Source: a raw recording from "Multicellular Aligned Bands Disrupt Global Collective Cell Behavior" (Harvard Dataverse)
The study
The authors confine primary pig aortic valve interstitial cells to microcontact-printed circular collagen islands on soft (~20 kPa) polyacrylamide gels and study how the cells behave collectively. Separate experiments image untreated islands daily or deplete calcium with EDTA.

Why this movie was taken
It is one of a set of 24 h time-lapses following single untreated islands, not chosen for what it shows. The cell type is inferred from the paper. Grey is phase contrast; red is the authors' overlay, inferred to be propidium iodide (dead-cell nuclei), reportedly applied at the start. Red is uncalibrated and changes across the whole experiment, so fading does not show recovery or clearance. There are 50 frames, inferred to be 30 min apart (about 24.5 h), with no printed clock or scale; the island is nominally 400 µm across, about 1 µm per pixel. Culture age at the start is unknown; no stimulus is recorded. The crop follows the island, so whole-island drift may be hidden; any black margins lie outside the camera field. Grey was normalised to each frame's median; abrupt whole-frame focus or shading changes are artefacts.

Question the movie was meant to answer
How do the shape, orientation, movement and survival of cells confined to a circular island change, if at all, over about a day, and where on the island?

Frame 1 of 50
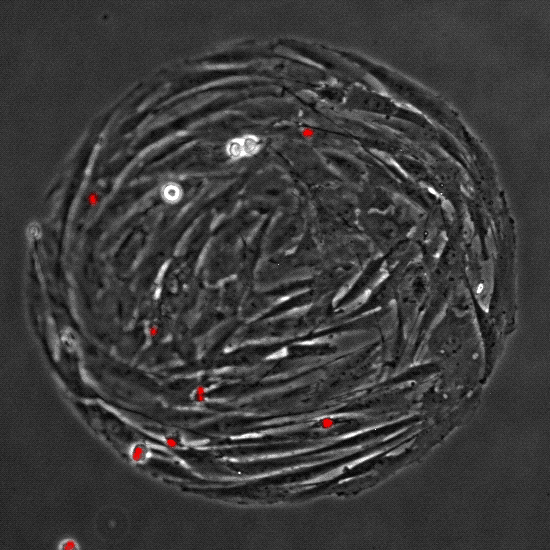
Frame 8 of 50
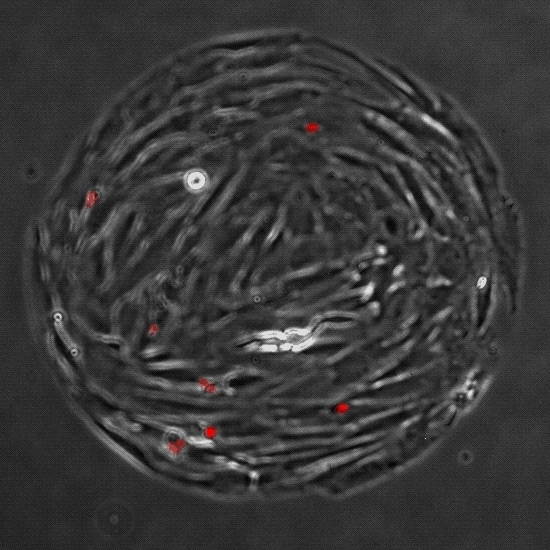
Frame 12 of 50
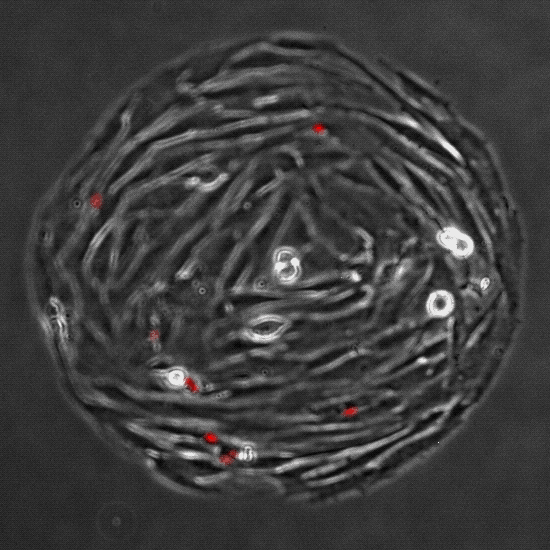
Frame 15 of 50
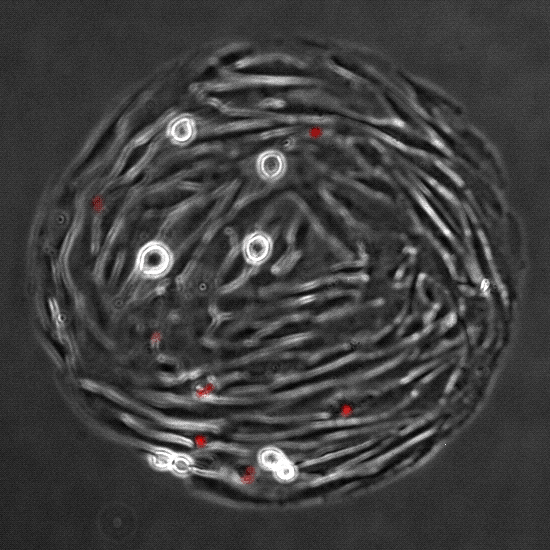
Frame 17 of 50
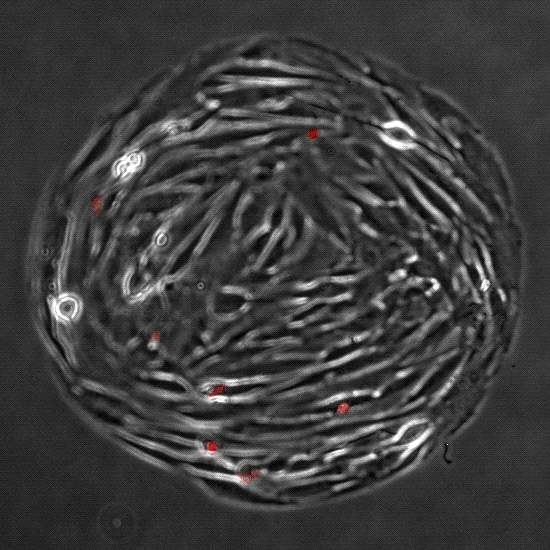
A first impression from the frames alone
Lower rim band switches from steady one-way transport to back-and-forth sliding, while the rest of the sheet barely carries its dead nuclei. Seen: the outermost lower nucleus advances rightward fairly steadily over frames 1-19, by roughly a quarter of the island width (about 110 µm by eye, taking the island as 400 µm). After frame 26 it makes no comparable net advance: left to about frame 30, right to 33, left to 36-38, right to about 43, then left again. The top, left and lower-left interior nuclei end the day close to where they began. Inference: the flow is a local shear band that changes mode rather than a slow rotation. Longer-range pulls may stall once bundles are crowded, leaving a contest between neighbouring bundles. Caveats: the nucleus may ride above the sheet, and its identity is not certain across the unstained frames 21-25.

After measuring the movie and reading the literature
A dead nucleus drifts with neighbours, then shuttles alone
One dead cell's nucleus in a disc of heart-valve cells travelled about 110 micrometres in roughly nine hours, the way the living cells beside it were also moving, and later went back and forth while those neighbours showed no matching motion.

What could not be tested comes first: nothing labels living nuclei, membranes or lysosomes, so who carries the dead nucleus, and whether it was engulfed, is unknown. The test that the claimed band reversal needs, late neighbours moving with the nucleus, came out mostly at chance.

A dead cell cannot crawl, so a dead nucleus that travels must be moved by living cells. The first reader took one such nucleus, low on the rim of an island of valve interstitial cells, as a marker of a whole band that goes from steady transport to back-and-forth sliding.

The motion of that nucleus, 1 of 7, is real. With drift removed it went 112 µm rightward over frames 1-19 (17 of 18 steps), then over frames 26-50 made long runs both ways and gained 3 µm. Two other nuclei stayed within 5 µm, so cropping did not produce it. The outer stain keeps its diffuse look across the unstained gap. But a second low nucleus also travelled 114 µm, with reversals in both halves, and the first moved inward from 184 to 124 µm from the centre, so its early and late motion belong to different bundles.

Early, the tissue reading holds in part. Living texture alongside and just inward moved the same way in 12-13 of 15 steps at 24-61 µm, more slowly than the nucleus. The lower arc drifted rightward at 135-167 µm radius while the outermost ring drifted the other way, and the top and left were near still. This is a local lane with shear.

Late, it does not hold. Neighbours agreed in 6-13 of 17 steps, mostly chance, while the same measure on the nucleus itself found the right sign in 13 of 17. The size of step was matched in only 7 of 17, so some sharing could be missed, and an earlier, cruder flow test had more late agreement. The lane lost its net drift; the reversals appear to be the nucleus's own. A persistent random walk gives so long an early gain in 15% of runs and one so straight in 2%, so a change of mode is itself only modestly supported.

Images suggest, for this one nucleus, transport by individual cells: an outlined vacuole-like body beside it, then stain drawn along one cell. A nucleus in 15-2 also went out and back, by about 100 µm each way, without such a body; 1 of 3 other movies shows this.

Opposed lanes in sheets of elongated cells are known. The source paper could not be opened. What is left is small: in one island, a dead nucleus stopped reporting its neighbours' motion.

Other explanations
1. The first reader's band that itself goes over to back-and-forth sliding, about 15%. For: the early shared lane and shear against the outermost ring, and the late signs in a check. Against: late neighbours mostly at chance with a working sign control; the nucleus changes bundle; the inner nucleus does not switch.
2. No change of mode: one persistent random walk, about 20%. An AR(1) walk with late-half statistics gives net >=112 µm in 15% of runs and net/path >=0.89 in 2.3%; with stronger persistence (0.7-0.8) the latter is 11-21%. The nucleus was picked as the most striking of seven. Against: the early motion is shared by neighbours and the late is not.
3. Debris lying on top of the sheet and pushed about, about 8%. It follows the bundle axis, but phase cannot tell on from in.
4. Identity swap in frames 21-25, about 5%; cannot make the reversals seen in continuous stain afterwards.
5. Crop jitter or overlay offset, under 2%; static nuclei in the same frames exclude it. The focus change at frame 26 coincides with the change in flow agreement; controls in both halves argue against it, without excluding it.

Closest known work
Nearest opened: PMC9120158 (passages), antiparallel streams 100-150 µm wide in endothelial sheets on grooves. Same: neighbouring aligned lanes moving in opposite directions with shear between them. Differs: stable positions, other cells and geometry, no dead nuclei. Left as new: only that a dead nucleus's motion agrees with neighbours early and not late, in one island.
PMC10019763 (passages): myoblast nematic layers migrating antiparallel; defect-driven bilayering, no dead nuclei.
PMC11095212 (passages): glioma oncostreams with neighbours moving in opposite directions.
PMC7244185 (abstract): model of elongated cells forming opposed streams.
PMC6071846 (Duclos 2018, spontaneous shear flow in confined cellular nematics): not in the open collection, known only as a citation; it may be closer.
PMC5712531 (abstract): fibroblasts engulf apoptotic cells. PMC3312890 (abstract): time-lapse of astrocytes collecting and engulfing dead cells. Neither was opened.

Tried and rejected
My first reading, that neighbours never shared the motion, was too wide: the sign test shows that they do early. Template tracking of the mark failed late and was replaced. First block matching was weak on real nuclei (0.26 on the outer nucleus itself), so it was repeated with smaller patches, a wider search, 15 positions, a shifted-series null and on-nucleus controls split by half. Kymograph velocities: shuffled controls reach ±0.76 µm/frame and a 3.3 µm/frame pattern reads 2.1. Rings disagree between methods: 163-167 µm early is about 0 in a check and +1.4 in a check. In 15-2 flanks moved with the nucleus in 11 of 16 patches on the way out (frames 9-12) and 9 of 24 afterwards, without an on-nucleus control.
Not possible here: living-nucleus labels, membrane or lysosome labels, traction, culture age, full paper.

